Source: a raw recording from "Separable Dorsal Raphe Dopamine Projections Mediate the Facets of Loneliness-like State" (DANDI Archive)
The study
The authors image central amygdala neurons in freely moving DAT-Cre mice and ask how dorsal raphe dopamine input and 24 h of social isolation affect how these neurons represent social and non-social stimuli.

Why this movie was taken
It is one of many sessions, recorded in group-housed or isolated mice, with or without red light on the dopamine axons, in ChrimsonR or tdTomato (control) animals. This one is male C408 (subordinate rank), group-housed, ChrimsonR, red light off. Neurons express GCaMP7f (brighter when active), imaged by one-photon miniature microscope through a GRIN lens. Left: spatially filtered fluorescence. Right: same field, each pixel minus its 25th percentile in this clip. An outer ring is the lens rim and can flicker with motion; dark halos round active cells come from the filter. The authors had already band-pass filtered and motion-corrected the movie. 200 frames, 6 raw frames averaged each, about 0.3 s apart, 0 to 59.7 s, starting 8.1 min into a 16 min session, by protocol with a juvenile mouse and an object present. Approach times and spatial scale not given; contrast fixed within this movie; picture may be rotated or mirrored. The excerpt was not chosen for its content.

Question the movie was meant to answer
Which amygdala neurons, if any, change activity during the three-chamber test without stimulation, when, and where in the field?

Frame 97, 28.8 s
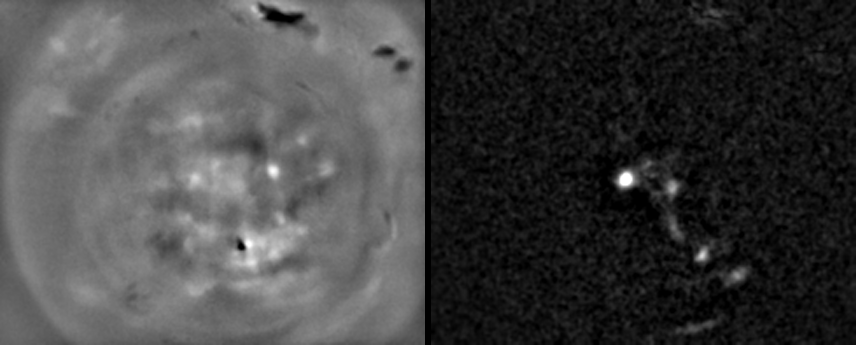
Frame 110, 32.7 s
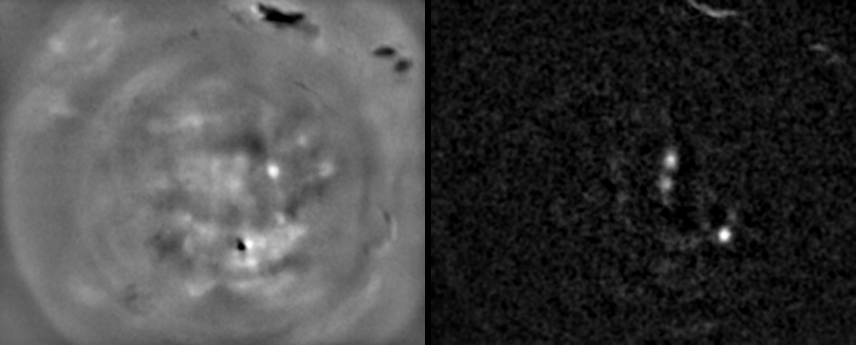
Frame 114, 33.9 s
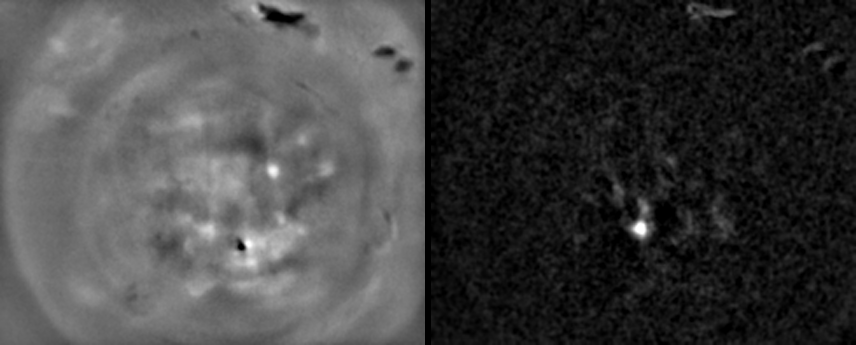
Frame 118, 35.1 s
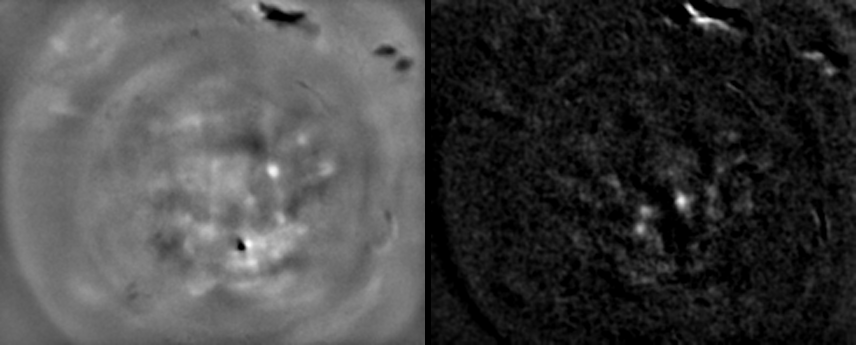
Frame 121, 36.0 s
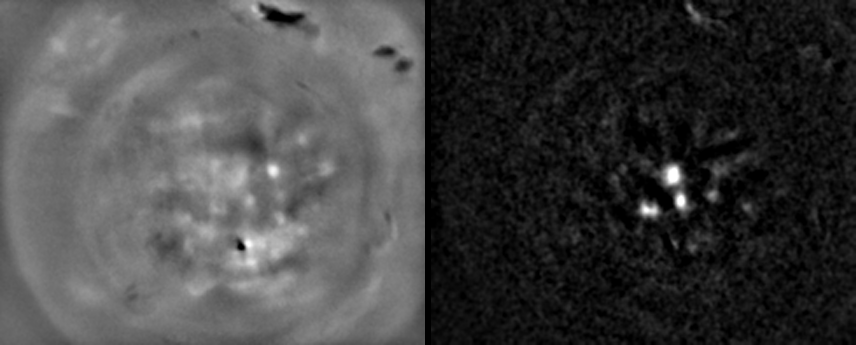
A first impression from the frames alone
Part of the 28.8 s constellation seems to return at 55 to 58 s. Frames: at 28.8 s the intense neuron beside the main soma is active with a small source just above its inner side, a strand running down toward the lower cells, a tilted elongated source on the rim side, and a thin low arc. At 57.9 s the same neuron is intense, a small source again sits just above its inner side, a strand lies along nearly the same corridor, and the tilted elongated source is at nearly the same place. The arc is faint again at 55.2 to 56.1 s. The match is partial: the lower compact cells differ, and the compact source below the dark patch is displaced by about half a soma width. This weakens my earlier wording that the neuron was recruited in 'new company'. Inference: a loosely recurring ensemble with shared input or shared neuropil. Alternatives are one branching or out-of-focus structure that always lights with that neuron, filter-halo edges around the same bright cell, or chance in a small field.

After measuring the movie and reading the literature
The returning pattern is partly one branching neuron
Part of what looked like a group of amygdala neurons lighting together twice is probably one neuron with fine branches, because a small spot beside it brightened at 16 of its 17 activity jumps across three recordings of one mouse, while the rest of the group did not reliably follow it.

Not run: the unfiltered recording, the full session, behaviour and a structural image were unavailable. Against my reading: the small source and strand also brighten without the intense neuron, in 16 of 32 and 10 of 20 events, and masking them leaves the two-bout pattern match unchanged (0.42 to 0.41).

The first reader's sighting is right. The small and tilted sources return within 0.4 px in both bouts, the strand and arc rise again, and motion in the bouts is below 0.4 px.

The members behave differently, however. In three sessions of this one mouse, the small source rises at 16 of 17 upstrokes of the intense neuron and the strand at 12 of 17 (p=0.006 each per session). Of 45 sources only the small one is coupled to the neuron in all three sessions. Median upstroke pictures show a curved thread from the soma to the strand. A path traced in the other two sessions is lit here at 1.29 units, against at most 0.39 for 67 rotated copies. Both companions fade to 0.02-0.22 of maximum two frames after the upstroke, when the soma is still at 0.65-0.77. They are therefore probably processes of that neuron, on pixels that other sources also reach. Whether they are dendrite or axon, and why they fade faster, is untested.

The remaining members are not shown to belong to it. The tilted source starts 5 frames after the neuron in one bout and 8 before its main rise in the other, although a weak rise of the neuron just preceded it there. Excluding the neuron and small source, 5 of 44 sources recur against 1.9 expected (p=0.032), but a looser window gives p=0.146. The lower cell follows the neuron here (p=0.006) but not reliably elsewhere (p=0.25, 0.85). The tilted source was nearly silent in the other sessions, so its absence there is weak evidence. A loose shared input is not excluded.

Could processing have made this? The filter leaves dark halos and can deepen undershoots, but not a companion that drops from 4.7 to 0.2 while the soma falls only from 31.5 to 17.3. Averaging six raw frames hides sub-0.3 s order. The one-minute excerpt leaves only two bouts here. One-photon projection overlays depths, so a crossing process of another cell could contribute.

The nearest paper I opened is PMC6338468, which describes fast diffuse arbor signals in striatum. In the parts of the source paper I read, neither neurites nor spontaneous recurrence is analysed. What is left as new is one example in one mouse; practically, a process may be counted as a second co-active cell.

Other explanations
1) Recurring ensemble with shared input (first reader), for the non-A members: about 15-20%. For: 5 of 44 sources recur (p=0.032); in this movie three further sources couple to A at p=0.011, two of them on the arc; the lower cell (271,255) rises after A here (mean step 5.5, p=0.006). Against: looser window p=0.146; none of those couplings reaches p<=0.05 in the other two sessions (lower cell p=0.25 and 0.85, though it rose by 8.7-21.4 at 3 of 9 upstrokes in one); tilted source order flips and it is uncoupled elsewhere (r=-0.06, 0.10), but it was nearly silent there, so that test is weak.
2) Shared neuropil, or s as a separate small cell tightly coupled to A: about 12%. For: half the s and path events occur without an A upstroke. Against: continuous narrow curved path with negative flanks in three sessions.
3) Filter halo around A: about 3%. s is 4.7 when A is 31.5 (frame 194) but 0.2 when A is 17.3 (frame 196); control positions beside A go negative. The negative halo can, however, deepen the late undershoot of s and path.
4) Motion: about 2%. The strand has some correlation with residual x shift (0.48), but the same path recurs in three sessions.
5) Chance in a crowded field: leading account of the remaining members, about 60-65%. The tilted source and arc correlate with the below-patch source (0.81, 0.75), in this movie, and could be a separate group.

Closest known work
Nearest: PMC6338468 (opened), microendoscopic GCaMP6s imaging of striatal cholinergic interneurons. Same: one-photon signal from axodendritic arbors, decaying faster than somata (median 2.32 vs 4.35 s), attributed to back-propagating spikes. Differs: diffuse shared neuropil beginning about 2 s before the soma, not one resolved process of one amygdala cell; no such lead here.
PMC6664352 (opened in part): review; dendritic calcium can report back-propagating spikes, and soma decay is expected to be slower than proximal dendrite. General, not amygdala.
PMC5871355 (opened in part): CNMF-E; says somas and smaller axon or dendrite segments can be detected separately in one-photon data, and merges components. Method, not this case.
PMC8376248 (not opened): lasting cortical ensembles; bears on the reader's hypothesis only.
Left as new: only this one example in central amygdala, in one mouse.

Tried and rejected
Whole-template matching: no frame outside the bouts and their edges matched as well, but the score is driven by the tilted and below-patch sources and barely changes when A's processes are masked, so it tests neither account cleanly. Regression on A's level and rise with three upstrokes mixed in other cells. Search for processes in two other mice: maps dominated by band-like motion or vessel patterns, so neither repeat nor absence; two other cells in the main movie show what may be processes, with 2-3 events each. My first version called the pattern 'mostly' one neuron and gave 92%; the tests in a check (non-A events of s and path) made me narrow this.

